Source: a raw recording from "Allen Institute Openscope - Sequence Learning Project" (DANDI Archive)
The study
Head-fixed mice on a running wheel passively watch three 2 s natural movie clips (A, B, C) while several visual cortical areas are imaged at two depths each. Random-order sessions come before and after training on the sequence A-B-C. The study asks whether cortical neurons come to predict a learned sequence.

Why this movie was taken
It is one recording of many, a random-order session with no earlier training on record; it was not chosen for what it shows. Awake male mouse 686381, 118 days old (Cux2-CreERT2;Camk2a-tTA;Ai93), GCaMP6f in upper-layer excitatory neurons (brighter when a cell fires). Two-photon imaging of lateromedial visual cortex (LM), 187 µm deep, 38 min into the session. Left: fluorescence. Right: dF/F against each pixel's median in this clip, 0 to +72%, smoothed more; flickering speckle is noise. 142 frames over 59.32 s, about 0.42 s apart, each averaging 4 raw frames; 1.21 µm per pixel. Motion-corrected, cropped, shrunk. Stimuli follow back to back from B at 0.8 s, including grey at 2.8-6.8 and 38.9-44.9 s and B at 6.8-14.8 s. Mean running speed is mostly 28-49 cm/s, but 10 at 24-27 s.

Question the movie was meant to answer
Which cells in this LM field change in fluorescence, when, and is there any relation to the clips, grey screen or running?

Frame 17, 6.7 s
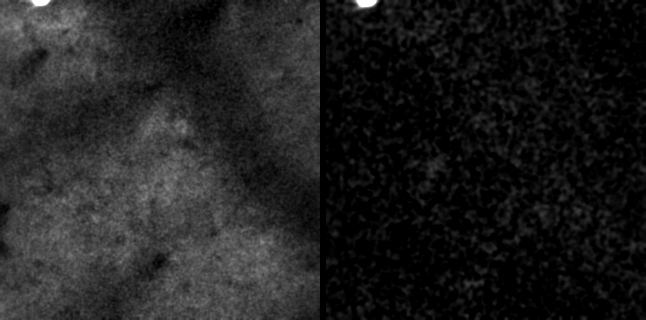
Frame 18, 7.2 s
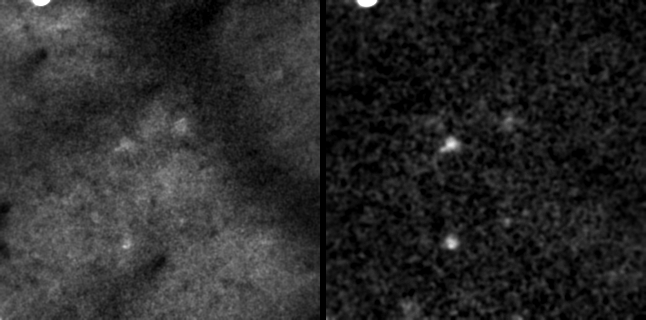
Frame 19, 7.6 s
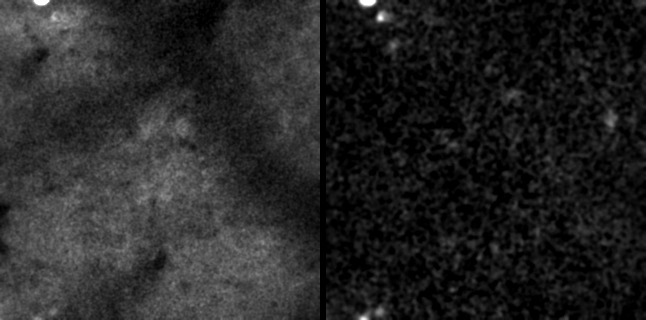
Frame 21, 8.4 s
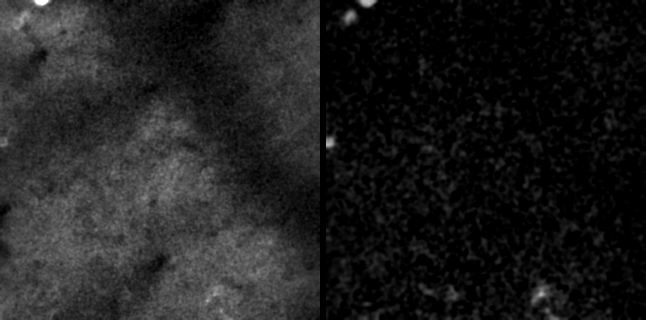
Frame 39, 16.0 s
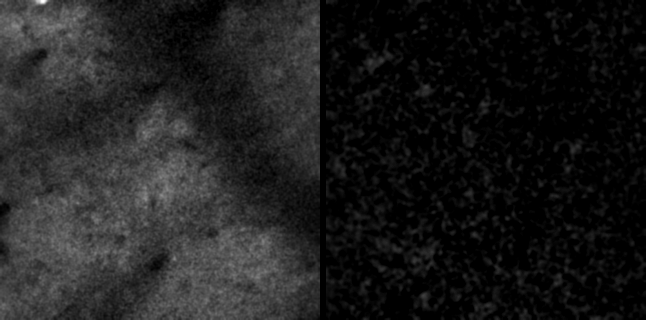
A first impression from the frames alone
One LM neuron marks the end of any clip, whichever clip it was. Seen: this soma lights within about 1 s of grey replacing a clip in 8 of 8 changes, after A, B and C, and is often the only active cell (3.4, 32.0, 35.3, 59.3 s). It stays silent when grey simply continues through 4.9 and 40.9-44.9 s, and at changes from one clip to another. Most other cells in this field prefer one clip. Inference: it reports loss of contrast, motion or structure, or a luminance step, rather than grey itself. It could supply LM with a content-independent boundary signal. An ordinary off response is the simplest explanation.

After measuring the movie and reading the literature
LM neuron fires when clips give way to grey
One neuron in a mouse's visual cortex brightened all eight times that a film clip was replaced by a grey screen, whichever of three clips it was, and at none of 22 other changes; the next day it did so at six to eight of nine, more weakly.

Two limits come first. Whether luminance or structure drives the response could not be tested, because the clip frames and receptive field are not available. A test for suppression during clips found none.

A pyramidal-looking soma in the lower left of this LM field is silent for most of a minute and brightens at one kind of event: a clip being replaced by grey. It did so at eight of eight such changes, after each of three clips, peaking at 31-62%, and at none of twelve clip-to-clip cuts, seven grey-to-clip changes and three continuations of grey. This holds for three ROI sizes and without background correction. It is the only one of 38 ROIs to do so. Motion, saturation, repeated frames, frame averaging, display and neuropil do not explain it.

The strongest evidence is the next day's recording of the same field, since the cell had been chosen from day one. At the registered place the same soma responds at six to eight of nine clip-to-grey changes, depending on ROI and correction, and at none of 21 others. One A change failed and one A and both B changes were weak, so independence of content is less clean than on day one. The mouse ran on day one and hardly moved on day two, so running is not needed. Day, running and A-B-C training differ together, so the smaller responses cannot be assigned. One V1 ROI in another mouse did something similar at three of five changes; three further movies had none.

The first reader's observation is right; the interpretation is half right. The response is not to grey as a lasting state, since it decays while grey continues. But 'marks the end of any clip' and 'boundary signal' go too far: a clip followed by another clip gave nothing in 21 of 21 cuts over two days. I favour an offset response to loss of contrast, motion or structure, because clips and cuts should hold local decrements that the cell ignores; this is inference. A luminance step into grey remains possible, and the mechanism is open.

The kind is known. STIM-OFF clusters without image specificity, commoner in higher areas than V1, are reported in spiking data (PMC12094227), and grey-responsive cells in V1 (PMC10849505). What is left is a near-silent LM cell with a brief response, the clip-to-clip control, and recurrence on a second day. The record reports none of this and no paper was found. Deciding test: average this ROI over the full session by last-frame luminance and contrast, then fade contrast at constant luminance.

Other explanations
1. Simple OFF (luminance-decrement) cell with each clip ending brighter than grey in its receptive field, about 25%. For: simplest circuit; day-2 size differences between clips. Against: no response at 21 of 21 clip-to-clip cuts or inside clips, where local decrements should occur (inference, clip pixels not seen).
2. Grey-preferring cell that adapts quickly. Against: 0 of 6 grey-to-grey onsets. But continued grey is no physical change, so this cannot be told from an offset response without another kind of blank.
3. Content-independent event-boundary signal (reader's suggestion), about 3%. Against: 0 of 21 clip-to-clip boundaries.
4. Arousal, pupil or eye movement at grey onset, about 4%. Pupil not available. Against: 1 ROI of 38 and 1 of 27, both running states, starts in the onset frame.
5. Artefact (monitor light, motion, neuropil), under 1%: one soma, ring opposite in sign, no shift, repeats at the registered place.
Percentages for rivals 1 and the main explanation divide the same offset class.

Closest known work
Nearest: PMC12094227 (opened by passages), Sci Adv 2025, Allen spiking data across mouse visual areas in a change-detection task. Same: STIM-OFF clusters 4-5 active after stimulus removal, not image-specific, in all visual areas, more frequent in higher areas than in V1, similar over high and low running; release from inhibition at offset proposed. Differs: flashed images in a task; step-like or ramping activity and high spontaneous rates, against a near-silent cell with a brief transient after movie clips. Left as new: the clip-to-clip control (0 of 21) and one imaged LM cell found again on a second day; I did not see either in the passages read.
PMC10849505 (opened): V1 layer 2/3, learned grating sequences. Same: grey-responsive cells and timed activity in grey. Differs: V1, gratings.
PMC4537103 (opened): V1 late activity after brief flashes. Differs: the LFP activity was not evident for flashes over 200 ms, and the authors separate it from the OFF response.
PMC8057817 (abstract only): OFF responses in auditory cortex; other modality.

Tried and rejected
- Suppression during clips: looked for, not found on either day.
- A spot at (76,83) co-varies with the soma (r=0.63; next day at (81,117), r=0.53) on both days. It is weak (peaks at most 0.24) and could be a neurite or another off cell; not used.
- Day 2 small values outside the rule: 0.094 (3.3 SD) in the frame at grey-to-A 56.8 s, and a late 0.07 bump about 1.4 s after the failed 50.8 s change. Both under 5 SD.
- Earlier rise after A and C than after B: time base too coarse, not claimed.
- Time since the last offset, number of preceding clips: no consistent relation.
- V1 ROIs (52,246) in rec_16015186 and (224,251) in rec_16015010: only one or two changes, not off cells.

